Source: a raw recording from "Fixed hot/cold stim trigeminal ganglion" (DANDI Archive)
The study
Two-photon calcium imaging of larval zebrafish while flowing water is warmed and cooled in a fixed sequence, asking how neurons respond to hot and cold. The trigeminal ganglion holds the somatosensory neurons of the head; the dandiset also names the lateral hypothalamus.

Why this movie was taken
One of several planes recorded in fish 83 (index 3), each with its own run of the sequence; not chosen for its content, so it may be uneventful. Larva 6 days old, nac -/-; Elavl3-H2B:GCaMP6s, a nuclear neuronal indicator that brightens as calcium rises. The file name says 'vglut', possibly a second label. Single panel aimed at the trigeminal ganglion; neighbouring brain and ganglia may appear, and no label identifies structures. 198 frames, 0-1073 s, 5.4 s averaged each, so brief events are blurred; 0.434 µm pixels, about 167 µm across. Fixed contrast, smoothed; no motion or bleaching correction. Sideways or depth shifts can mimic activity. Water (°C): 24.7 at 0 s, 18.3 at 76, 25.3 at 113, 31.0 at 170, 28.7 at 193, 34.1 at 222, about 32 to 319, 18.0 at 413, held to 497, 24.8 at 541, 25.5 at 626, 32.3 at 660, held to 734, 25.4 at 807, 18.1 at 920, 17.7 at 969, 28.8 at 1020, 25.3 at 1051, 32.3 at 1073.

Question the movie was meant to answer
Does nuclear fluorescence in this plane change with water temperature, and if so where and when?

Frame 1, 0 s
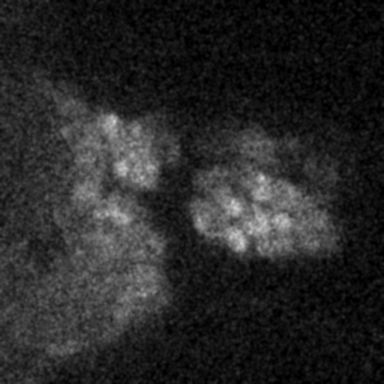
The trigeminal ganglion gathers the cell bodies of the neurons that sense touch, chemicals and temperature on the head. Each neuron sends one branch into the skin as free endings and another into the hindbrain. In other work on larval zebrafish, nociceptive neurons respond to noxious heat above 37 °C through transducers such as Trpv1 (PMC12633415); how they respond to the milder warmth used here is less clear. Spikes admit calcium, which spreads into the nucleus, where H2B-GCaMP6s reports it as a slow, smoothed rise. The coming ramps test which neurons follow heat, cold or the change itself, and whether they repeat or adapt.

The compact, sharply bounded group of rounded nuclei, roughly 65 µm long and called the main ganglion here, could be the trigeminal ganglion, but position alone does not settle it. In younger larvae the rounded anterior lateral line ganglion lies directly behind the trigeminal one (PMC11844535). The compact group may be that ganglion, with trigeminal neurons in the fainter group beside it or the brighter cluster at the brain's edge. The broad, dimmer sheet across the dark gap is probably the margin of the brain.

At 24.7 °C, near the middle of the range to be tested, the system is at its starting baseline. Several main-ganglion nuclei, each about 8-10 µm across, already outshine their neighbours. They may hold more resting calcium or be firing, but differing indicator expression or depth in the plane would look the same, so only change over time can identify a response.

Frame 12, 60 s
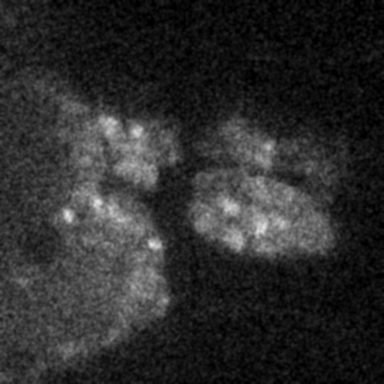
As the water cools toward 18 °C, the main ganglion shows no shared calcium rise, while a few neurons at the brain's edge and inside the brain begin to brighten. In the edge cluster, one nucleus only modestly bright at 5 s is clearly brighter by 60 s, at about 20 °C. A deeper brain nucleus near the round dark area emerges from about 54 s while its surroundings barely change, so it probably reflects a calcium rise. A neuron at the brain margin is bright at 11 s, fades by 49 s and is bright again at 60 s, as expected of intermittent firing rather than steady tracking of cooling. All could be spontaneous, and only the later cooling ramps can show whether cold drives them.

A few main-ganglion nuclei, including one near the upper edge, dim by about 11 s, while two central ones stay bright. Warm-sensitive neurons could be losing resting drive as the skin cools. However, this early dimming comes as the pattern of nuclei shifts, so a change in depth is at least as likely.

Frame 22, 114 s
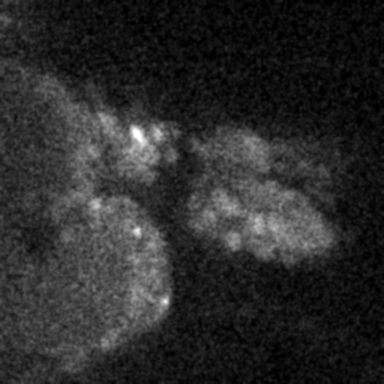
Cold now recruits neurons in three places, while the main ganglion changes little. As the water falls to 18.3 °C at 76 s, one edge-cluster nucleus becomes very bright and stays so at 87 s, and one in the fainter group beside the ganglion stands out from about 65 to 82 s. The fainter group as a whole is nearly half as bright again as at 10-40 s, against about 7% in the main ganglion. The brain-margin nucleus and the one near the dark area stay bright to 76 s, then fade as rewarming begins. The ganglion keeps its pattern to 98 s, so calcium rising with cold is likelier than depth. Zebrafish lack the mammalian cold channel gene trpm8 (PMC4614861), so the transducer is uncertain.

Different neurons appear on rewarming. The edge-cluster cell is dim by 98 s, but at 108-114 s its spot is bright again and two neighbours nearer the ganglion emerge with it, at about 25 °C. The ganglion is starting to blur, so depth may contribute. In neighbouring planes of this fish, however, one of these neighbours switches on within about 10 s at the same point, which favours rewarming as the trigger. The brightness returning at the cold cell's own spot weakens a purely cold-driven reading of that cell.

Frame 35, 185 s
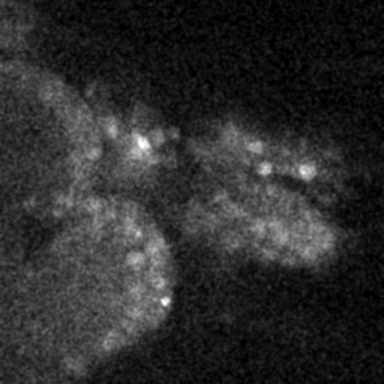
Neurons switched on by rewarming now dominate the edge cluster as the water heads for its first warm peak (31 °C at 170 s). The two nuclei that joined the cold-responsive cell by 114 s are brightest near 125 s and nearly vanish by 153 s; one returns strongly at 168-185 s. Tissue moving through the plane shapes this pattern: at 153 s the ganglion nuclei sharpen while the edge-cluster and brain-margin nuclei fade, and by 185 s the ganglion blurs as the fainter group sharpens. In neighbouring planes of this fish, the returning cell stays bright through much of this period, including the gap seen here. Its firing is therefore probably more sustained than it looks here.

Three scattered neurons in the fainter group beside the ganglion are candidates for a heat response. Two are absent or indistinct at 163 s, one is faint at 174 s, and all three stand out by 185 s, when the water is already cooling. Slow calcium build-up and clearance in the nucleus could explain that lag. One of them probably also brightened at 130-136 s, then was lost. Depth is a serious rival for these cells, so repetition at the next peak would strengthen the heat reading only if the plane matches. The main ganglion shows no common rise.

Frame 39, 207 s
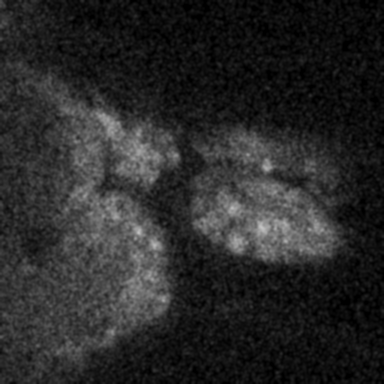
The main ganglion's neurons come back into focus as water cools to 28.7 °C (193 s) and rewarms, but this looks like tissue moving through the plane more than a heat response. From 196 s, several nuclei and the ganglion's border sharpen together, while the edge-cluster and brain-margin nuclei fade, much as at 153 s. For the edge-cluster cell switched on by rewarming, however, neighbouring planes of this fish show it falling quiet between about 196 and 217 s too, so its calcium is probably clearing as well. It does not simply follow heat.

The three candidate heat neurons beside the ganglion fade in sequence: one by 191 s, the second between 196 and 202 s, while the third remains faint at 207 s. Calcium clearing from the nuclei after the first warm peak would fit, with the staggering reflecting different firing or clearance. A tilted shift could also remove them one by one. None has rebrightened by 207 s despite rewarming, so they do not simply track temperature, although lag or loss from the plane could hide a response. One brain-margin neuron stands out at 196-202 s and may be independently active.

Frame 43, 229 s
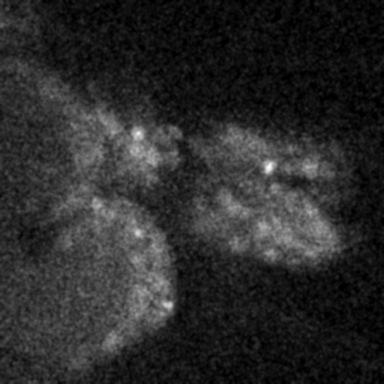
As the water climbs to its second warm peak (34.1 °C at 222 s), one candidate heat neuron beside the ganglion probably responds again. Its nucleus, faint at 207 s, is brighter by 212 s and strongest at 223-229 s, a gradual rise that fits calcium accumulating during sustained firing. A second candidate, farther from the brain, brightens mainly by 229 s. This repeat strengthens the heat reading, although the ganglion is blurring as its neighbours sharpen, as at 185 s. The first nucleus began rising before that blur, so depth alone explains it less well.

Several nuclei at the main ganglion's outer end flare together at 212 s, at about 33 °C, and have largely faded by 218 s. The ganglion jumps about 1.6 µm in the same frame and partly returns, so the larva probably struggled. Movement adds to the flare, but neighbouring planes of this fish show the same outer cells bursting together near this moment of warming and fading over 5-15 s, so a synchronous calcium burst is likely. Heat could drive it directly, or the cells could be mechanosensory and respond to the struggle. One edge-cluster nucleus then brightens from 218 to 229 s at the spot of the cold-responsive cell, which weakens a purely cold-driven account of it.

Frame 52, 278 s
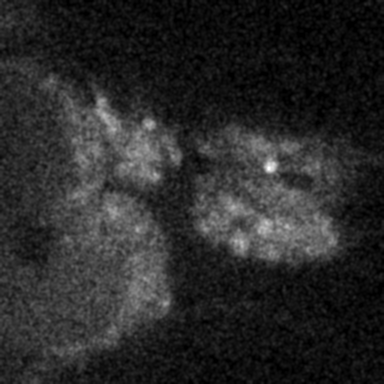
With the water held near 32 °C, the main ganglion shows no sustained calcium rise, but the strongest candidate heat neuron beside it probably keeps firing in bouts. Its nucleus stays bright to 251 s, nearly merges with its neighbours at 261 s, then recovers partly at 272 s and strongly by 278 s. The ganglion's nuclei sharpen by 261 s, so movement could explain the loss. However, their pattern is similar at 278 s, making a renewed calcium rise the better explanation for the recovery. The second candidate declines from 245 s and has not returned, consistent with adaptation to steady warmth or loss from the plane.

The ganglion's outer end flares again at 256 s with another brief outward jump of about 1 µm. This second burst, well into the warm hold, need not mark heat onset and fits cells firing during a struggle.

At the brain margin, one neuron flares at 240 s and is gone by 251 s, while another peaks at 240-245 s and fades more slowly, which suggests separate bursts. The edge-cluster neuron that brightened to 229 s is lost by 240 s. A different one, about 6 µm away, stands out from 256 s, and another near the cluster's inner tip brightens over the same seconds, so warmth may recruit a new set.

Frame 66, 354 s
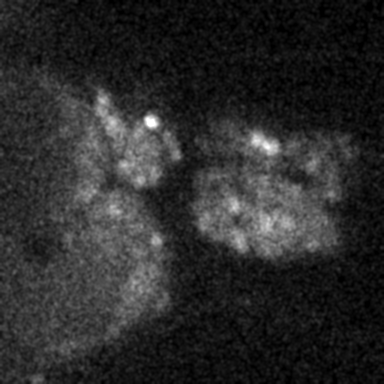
Individual neurons switch activity as the warm hold gives way to cooling, while the main ganglion still shows no shared calcium change. The strongest candidate heat neuron stays bright through 321 s, then fades from 327 s and is essentially lost by 343 s. This fits reduced firing as water cools after 319 s, and the ganglion's similar pattern through 327 s makes depth a weaker explanation for the first drop.

A second neuron beside it brightens from 289 s, during steady warmth, and stays bright to 354 s, so cooling onset did not start its rise. By 343 s a third, adjacent nucleus joins it as cooling proceeds, at the spot of the fainter-group cell seen near the 76 s cold trough. That makes it a probable repeat of a cooling response.

In the edge cluster, one nucleus is modest through 316 s, jumps at 327 s and is brightest at 354 s while its neighbours change little: a likely calcium rise, and the best cooling candidate there. It lies about 6 µm from the cold-responsive cell of 76 s, so it is a different neuron, and it was already weakly active in steady warmth. The cell at the cluster's inner tip rises with it at 316-332 s. The brain-margin nucleus bright at 305 s and again at 354 s looks intermittent.

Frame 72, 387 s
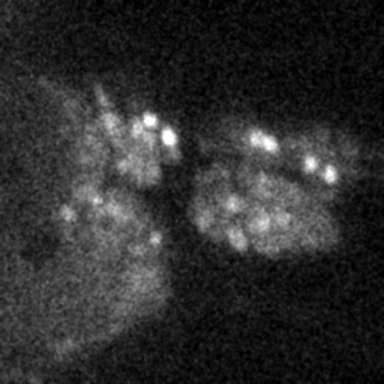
Cooling, from roughly 27 to 21.5 °C, now coincides with calcium rising in a small set of neurons, the clearest cooling-linked pattern so far. In the edge cluster, a second neuron beside the one already bright climbs from about 365 s and is brightest at 387 s. In the fainter group beside the ganglion, two neurons farther from the brain rise modestly from 359-365 s, then strongly by 381 and 387 s. Staggered, progressive rises fit calcium accumulating as firing builds, perhaps with different thermal thresholds.

The main ganglion shows no common rise and keeps nearly the same pattern, and the bright pair beside it changes little, so a depth shift explains these rises less well. The first edge-cluster neuron dips around 365-370 s and recovers, so it does not simply follow temperature.

Inside the brain, a nucleus beside the round dark area stands out at 387 s, in the same place as the cell seen at 54-76 s, also during cooling. A brain-margin neuron, bright at that trough too, is brightening slowly, so the cooling signal may reach the brain. The cold hold should show whether these neurons follow cold or the fall itself.

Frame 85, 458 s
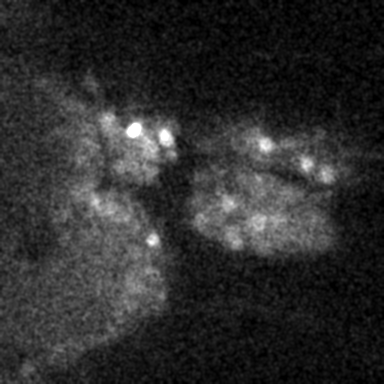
The cooling-linked neurons now separate by time course, as the water reaches 18 °C at 413 s and is held there. In the fainter group, the two neurons farther from the brain stay bright through 425 s, the nearer one strongest around 409-425 s, then both decline by 447-458 s despite steady cold. The response is broader than single cells: at 403-425 s the fainter group and the edge cluster are each about 65% brighter than at 310-330 s, before most of the cooling, against about 11% in the main ganglion. Falling temperature, or a cold response that adapts, would fit the decline.

The edge cluster recruits another neuron by 398 s, deeper toward the brain, which remains very bright to 458 s. It sits where the cell bright at 76 s did, so it is the best candidate for sustained cold activity. Of the two already bright there, the one nearest the ganglion weakens but persists; the other is lost by about 436 s.

Beside the ganglion, the member of the bright pair nearer the brain fades by 409 s while its partner persists. The ganglion itself hardly changes, so depth alone poorly explains these opposite changes. One brain-margin neuron stays raised through the hold, another possible cold-following cell, while the nucleus near the dark area peaks around 409-419 s and is gone by 425 s, as a transient cold response would be.

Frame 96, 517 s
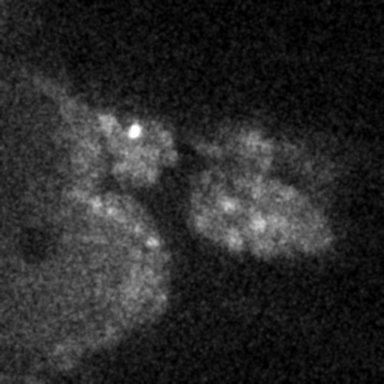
The neurons beside the ganglion stop signalling while the water is still held at 18 °C, so their calcium does not simply track cold. The outermost of the two cooling-linked cells is nearly lost by 479 s. The remaining member of the former bright pair fades into its surroundings by then, and the last cooling-linked cell dims from 490 s. By 485-497 s the fainter group as a whole is back near its level before cooling, while the edge cluster is still about a third brighter. The ganglion keeps much the same nuclei, so adaptation, with calcium clearing slowly from nuclei, explains this staggered decline better than depth.

Edge-cluster neurons hold their calcium longer. The one nearest the ganglion stays bright to 496 s, weakens by 507 s and is lost by 517 s, soon after rewarming begins at 497 s, as expected if cold sustained its firing. The ganglion's pattern is steady over those seconds, so movement is a poor explanation. The deeper neuron remains very bright at roughly 21 °C; slow clearance or activity independent of cold could explain that. The brain-margin neuron that followed the cold is still raised at 506 s and begins to fall by 517 s. The main ganglion shows no common response.

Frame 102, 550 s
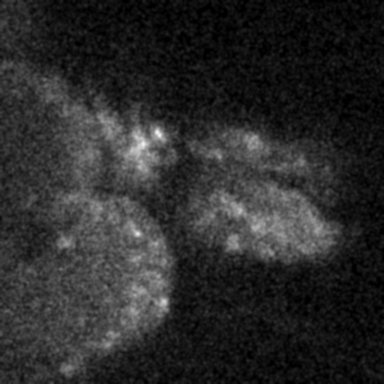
The long-active edge-cluster neuron now falls quiet as the water rewarms, which strengthens the case that cold sustained its activity. Its nucleus, very bright from 398 to 517 s, dims by 523 s, is faint by 528 s and is almost level with its neighbours by 534 s, at roughly 21 to 24 °C. The ganglion keeps nearly the same nuclei over those seconds, so firing that stopped early in rewarming, followed by slow nuclear calcium clearance, explains the loss better than depth. The brain-margin neuron that brightened with cold fades over the same seconds, while a deeper neighbour brightens at 528 s and persists.

Rewarming then excites a different pair. One edge-cluster neuron nearer the ganglion stands out from 539 s, near 25 °C, and a second at the cluster's centre brightens by 550 s. Both lie where two nuclei appeared at 108-136 s, during the first rewarming. The ganglion's pattern is redrawn around 550 s, so movement affects how bright they look. Neighbouring planes of this fish, however, show one of these neurons switching on at 533-544 s, so a repeated response to rewarming is likelier than movement alone.

The nucleus that appears beside the dark area at 550 s may be due to movement. The main ganglion shows no shared calcium rise.

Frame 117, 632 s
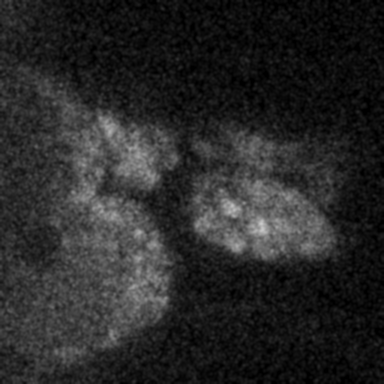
With the water near 25 °C until about 626 s, the neurons get a long, nearly neutral rest, and the response to rewarming dies away. The edge-cluster pair stays bright from 550 to 577 s, weakens by 588 s and is largely lost by 605 s. The cluster changes outline as the ganglion's brainward nuclei and border sharpen from 605 to 632 s, so a depth shift may hasten the loss. Neighbouring planes of this fish nevertheless show one of these neurons declining between about 590 and 640 s too, which fits firing that adapts once warming stops.

One brain-margin neuron stays bright through that change until 621 s, and a neighbour also stands out at 577 and 621 s. This suggests ongoing activity at neutral temperature, so temperature need not drive it. Both dim by 632 s, just as warming begins, but the plane is still shifting.

Two central main-ganglion nuclei stand out at 632 s. Because their rise began before warming and accompanies the sharpening, it is not yet a heat response.

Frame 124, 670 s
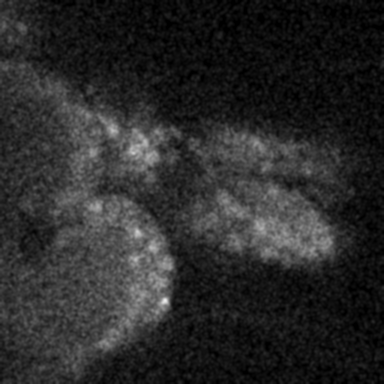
The second long warming, to 32.3 °C at 660 s, brings no shared calcium rise in the main ganglion. Its two central bright nuclei stay prominent to 643 s, but the one nearer the brain then blurs and dims while the other softens, which weakens any heat reading for the pair. From 654 s the ganglion's brainward half fades as the fainter group beside it broadens and sharpens, as near the earlier warm peaks. Tissue movement is therefore the likelier cause, and because it recurs near warm peaks, it could mimic heat responses.

One brain-margin neuron brightens by 654 s, peaks at 659 s and declines, while its neighbours change little, so a calcium burst is likely. Another, at the brain's outer edge, climbs from 659 to 670 s. The same nucleus stood out each time the ganglion blurred before, including at 25 °C (around 125 and 556-577 s), so it is probably a bright cell carried into the plane rather than a heat response.

No candidate heat neuron beside the ganglion has clearly flared again; slow nuclear calcium or the changed plane could hide a response.

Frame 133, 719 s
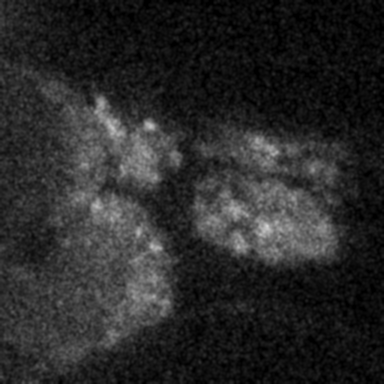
During the steady hold near 32 °C, the main ganglion again shows no sustained shared calcium rise, but its outer end bursts and other neurons begin to brighten. Several outer-end nuclei flare together at 686 s and are dim by 697 s, as at 212 and 256 s. All three flares came in water above 32 °C, each with a brief outward jump of the ganglion. In neighbouring planes of this fish the same cells also burst repeatedly in warm periods, sometimes fading over 10-15 s. Synchronous firing during heat-provoked struggles is therefore likelier than movement alone.

From about 697 s, the edge-cluster neuron that came on in the first warm hold brightens again, with the cell at the cluster's inner tip. The ganglion is also returning to focus, which may help reveal them. At the brain margin, the outer-edge nucleus fades by 697 s as the plane returns, and a neuron at the opposite end flares at 697 s and fades over about 10 s, probably a separate burst.

Beside the ganglion, two adjacent neurons stand out increasingly from 708 to 719 s. They could be heat candidates responding late, but the sharpening ganglion suggests the returning plane may be revealing them.

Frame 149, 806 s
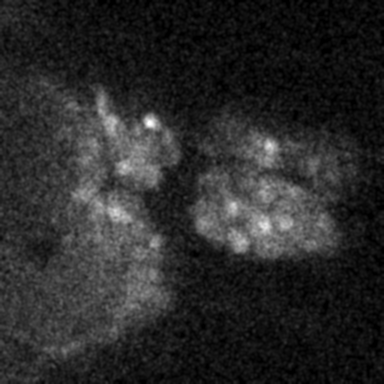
As the water cools from about 32 to 25 °C after 734 s, calcium climbs in a small set of neurons while the main ganglion shows no shared rise, much as in the first long cooling. An edge-cluster neuron, modestly bright at 719 s, keeps rising and is strongest around 773-795 s, still bright at 806 s. It lies where the cell that jumped at 327 s did, and the cell at the cluster's inner tip again rises with it, peaking near 773 s. This is a repeat, but both began brightening during the warm hold in each cycle, so cooling strengthens activity that warmth had already started.

Beside the ganglion, a neuron flares by 763 s and a neighbour joins it by 779 s; both weaken by about 795 s, and another nucleus stands out by 806 s. Their places match the second neuron of the first cooling, the former heat candidate and the later cooling cell. The heat candidate thus peaks here during cooling, which weakens a purely heat-driven reading.

The ganglion's nuclei brighten briefly at 730 s with a small jump, a weaker flare than at 686 s. A brain-margin neuron bursts at 746-763 s and is lost by 784 s. By 806 s many ganglion nuclei sharpen together, so movement probably explains their apparent brightening.

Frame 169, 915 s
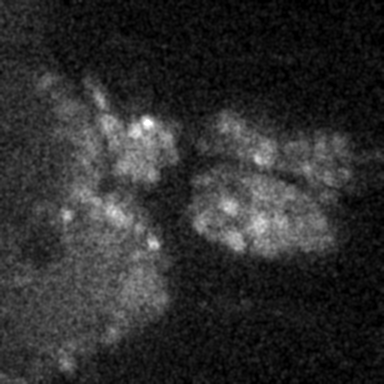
Calcium in an edge-cluster neuron falls while the water lingers near 25 °C, then rises again when cooling resumes. The water drifts only from 25.4 to 24.1 °C between 807 and 867 s, then falls to 18.1 °C by 920 s. The neuron's nucleus, very bright at 806 s, is much dimmer by 822 s and no longer distinct from 844 to 877 s. It returns from 888 s in the same place and is bright from 899 to 915 s, when a neighbour joins it at the spot of the neuron that held calcium through the first cold. The cell at the cluster's inner tip makes the same fall and return. The ganglion keeps its main bright nuclei throughout, so these are two bouts of firing, as expected of neurons driven by falling temperature.

The bright neuron beside the ganglion also fades by 822 s, and a slightly displaced one stands out at 915 s. The nucleus near the dark area reappears then, as in the two earlier coolings. With the plane so stable, a repeated response to cooling is likely. A brain-margin neuron, also bright in the earlier cold, stays bright from 844 s, while the main ganglion shows no shared response.

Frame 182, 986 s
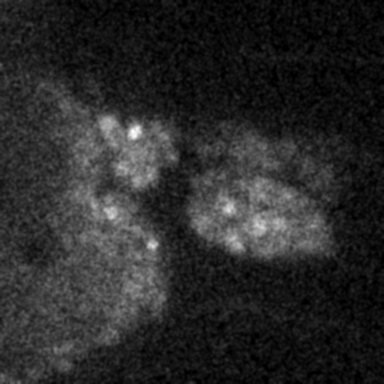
Calcium passes through the edge cluster in a staggered sequence during the second cold hold, near 18 °C. The neuron brightest at 915 s is still active at 926 s but fades by 937 s, while its brainward neighbour climbs and a third, on the ganglion-facing side, peaks around 948 s and is lost by 986 s. The brainward neuron stays very bright to 975 s, then dims at 986 s, soon after rewarming begins. It occupies the spot of the sustained neuron of the first cold hold, so it is the strongest repeated sign of cold-maintained firing; its neighbours probably adapt. By 920-945 s the fainter group and edge cluster are each about half as bright again as at 840-870 s, against 8% in the main ganglion.

In the fainter group, a neuron farther from the brain rises by 937 s, stays bright to 964 s and fades by 975 s, at the spot of the stronger of the two transient cells in the first cold. Its outer partner rises only weakly. The group blurs by 986 s, so depth may complete that loss. A brain-margin neuron that was also raised in the first cold peaks at 964 s, and the nucleus near the dark area is gone by 948 s despite steady cold, again transient. The main ganglion keeps its pattern and shows no shared response.

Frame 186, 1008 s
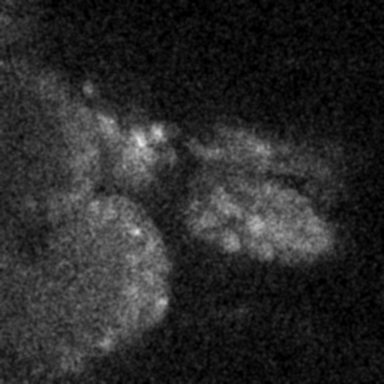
The edge-cluster neuron that held calcium through the cold falls quiet during rewarming, just as in the first cycle. Its nucleus, still the cluster's brightest at 986 s, dims by 991 s, is faint by 997 s and is lost by 1002 s, as the water climbs from about 22 to 28 °C. The main ganglion nuclei remain recognisable over those seconds, so firing that stopped, followed by nuclear calcium clearance, explains this better than depth alone.

At 1008 s, near 28 °C, two other nuclei brighten abruptly in the cluster. They lie where a pair appeared during both earlier rewarmings, at 108-136 s and from 539-550 s. The ganglion's brainward half blurs, the fainter group sharpens and the brain border is redrawn, so movement contributes. Neighbouring planes of this fish, however, show one of these neurons switching on between about 997 and 1024 s, so a third response to rewarming is likely.

One brain-margin neuron brightens gradually from 997 s. Its outer neighbour, raised through the cold, fades from 991 s and is lost at 1008 s, as after the first cold hold. The first may be independently active, and the shift probably completes the second's loss. The main ganglion shows no shared calcium rise.

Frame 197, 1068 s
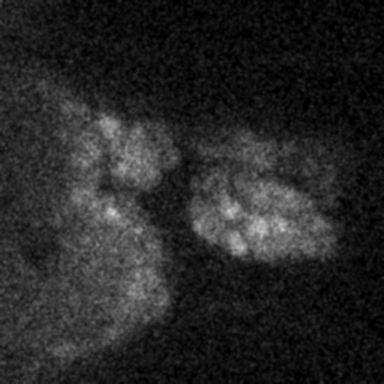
Two edge-cluster neurons now carry very high apparent calcium as the water passes 28.8 °C (1020 s). Their nuclei, the pair that appeared at 1008 s, are intense by 1013-1019 s, stay bright to 1046 s as the water cools again, and are lost by 1057 s, just after its dip to 25.3 °C. The rise fits rapid warming, with slow nuclear clearance prolonging it. The ganglion's brainward half blurs from 1019 to 1035 s and sharpens again by 1057 s, so the shift exaggerates both onset and loss. Constantly bright nuclei carried in from another depth are less likely, because the pair appeared in all three rewarmings and one of its cells also switches on and off in neighbouring planes of this fish.

An outer brain-margin nucleus shows nearly the same course, bright from 1013 to 1046 s and gone by 1068 s. It stands out whenever the ganglion blurs, whatever the temperature, so movement is the likelier explanation there. As water rewarms toward 32 °C, central ganglion nuclei look brighter by 1068 s, but their border sharpens with them. This is focus returning, probably lagging temperature, not a shared heat response.

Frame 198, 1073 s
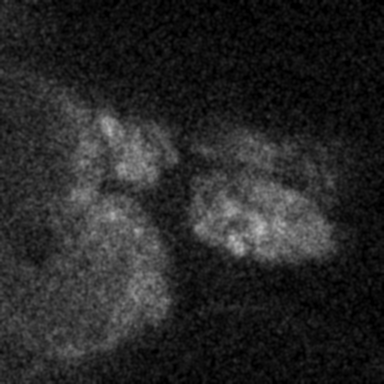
The main ganglion's neurons show no shared calcium rise as the water again reaches 32.3 °C. The central ganglion nuclei soften slightly instead, so their brightening at 1068 s was not the start of a heat response. One brain-margin neuron, distinct at 1068 s, falls almost to the level of its neighbours within a single 5.4 s frame. That is fast for nuclear calcium clearance, and the edge cluster and the ganglion's internal pattern are redrawn in the same frame, so movement is the likelier cause. A late heat response cannot be excluded, because the recording ends before slow nuclear calcium could build up.

Over the whole run, temperature-linked activity lies in the edge cluster and the fainter group, which brightened together in each cold period while the main ganglion barely changed. Within the edge cluster, one neuron held calcium through both cold holds, another pair came on in all three rewarmings, and a third set fired from late warmth into falling temperature. Heat responses remain uncertain because movement recurred near warm peaks. These two groups are therefore better candidates for thermosensory trigeminal neurons than the compact ganglion, which is probably a neighbour such as the anterior lateral line ganglion.

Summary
Trigeminal neurons carry skin signals into the hindbrain; their firing admits calcium, which nuclear GCaMP6s reports slowly. The compact main ganglion kept much the same bright nuclei and showed no sustained rise with heat or cold. Temperature-linked changes lay in the fainter group beside it and in the cluster at the brain's edge. Both brightened by about 35-65% in each cold period (76 s, 403-425 s, 920-945 s), against 7-11% in the main ganglion. One edge-cluster spot was bright near 76 s, from 398 to 517 s and from 921 to 986 s, and quieted early in both long rewarmings. A different pair there came on in three rewarmings (by 114 s, 539-550 s, 1008 s). Other neurons rose in late warmth, peaked in cooling and faded at or near the cold. Fainter-group cells rose with cooling, then declined during steady cold. The main ganglion's outer end flared at 212, 256 and 686 s, all above 32 °C and each with a brief jump of the tissue. Slower movement recurred on rewarming and near warm peaks and confounds heat readings.

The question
Yes, in part of the plane. Fluorescence follows temperature in the edge cluster and fainter group, not across the main ganglion. The best evidence is cold-held edge-cluster activity in both long cycles, transient cooling responses beside the ganglion, and a pair excited by each rewarming. Neighbouring planes of the same fish repeat these time courses, which makes depth alone unlikely. One edge-cluster neuron and another at its inner tip fell silent when cooling nearly stopped at 25 °C (844-871 s) and returned when it resumed, as expected of cells driven by falling temperature. Sustained heat responses are uncertain: the best candidate (212-321 s) did not clearly repeat in the second warm hold and peaked instead in cooling (779 s). The responsive groups are better candidates for trigeminal neurons than the compact ganglion, but nothing here labels them. Depth-corrected volumetric traces are needed.

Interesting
1. The edge-cluster spot active in cold was also bright during the first rewarming (108-136 s) and in heat at 229 s, within about 1 µm after alignment. One neuron might respond to both extremes or to arousal, or two cells may overlap in depth. Confidence is low. Volumetric imaging with randomised hot and cold steps would test it.

2. Edge-cluster neurons peak in sequence during the second cold hold (915-986 s), and rewarming then excites a different pair as the cold neuron falls silent. Different thermal thresholds and adaptation rates, or relayed activity, could explain this. Confidence is high for the order, low for the cause. Faster cytoplasmic imaging with anatomical labels would identify the cells; blocking synaptic transmission would separate relay from intrinsic adaptation.

3. The main ganglion ignores temperature, yet its outer cells flare together in warm water. It may be the anterior lateral line ganglion, which lies directly behind the trigeminal one in younger larvae (PMC11844535), with mechanosensory cells driven by struggling. Confidence is moderate for the bursts, low for the identity and cause. Labels for trigeminal and lateral line neurons, together with tail tracking, would test both.

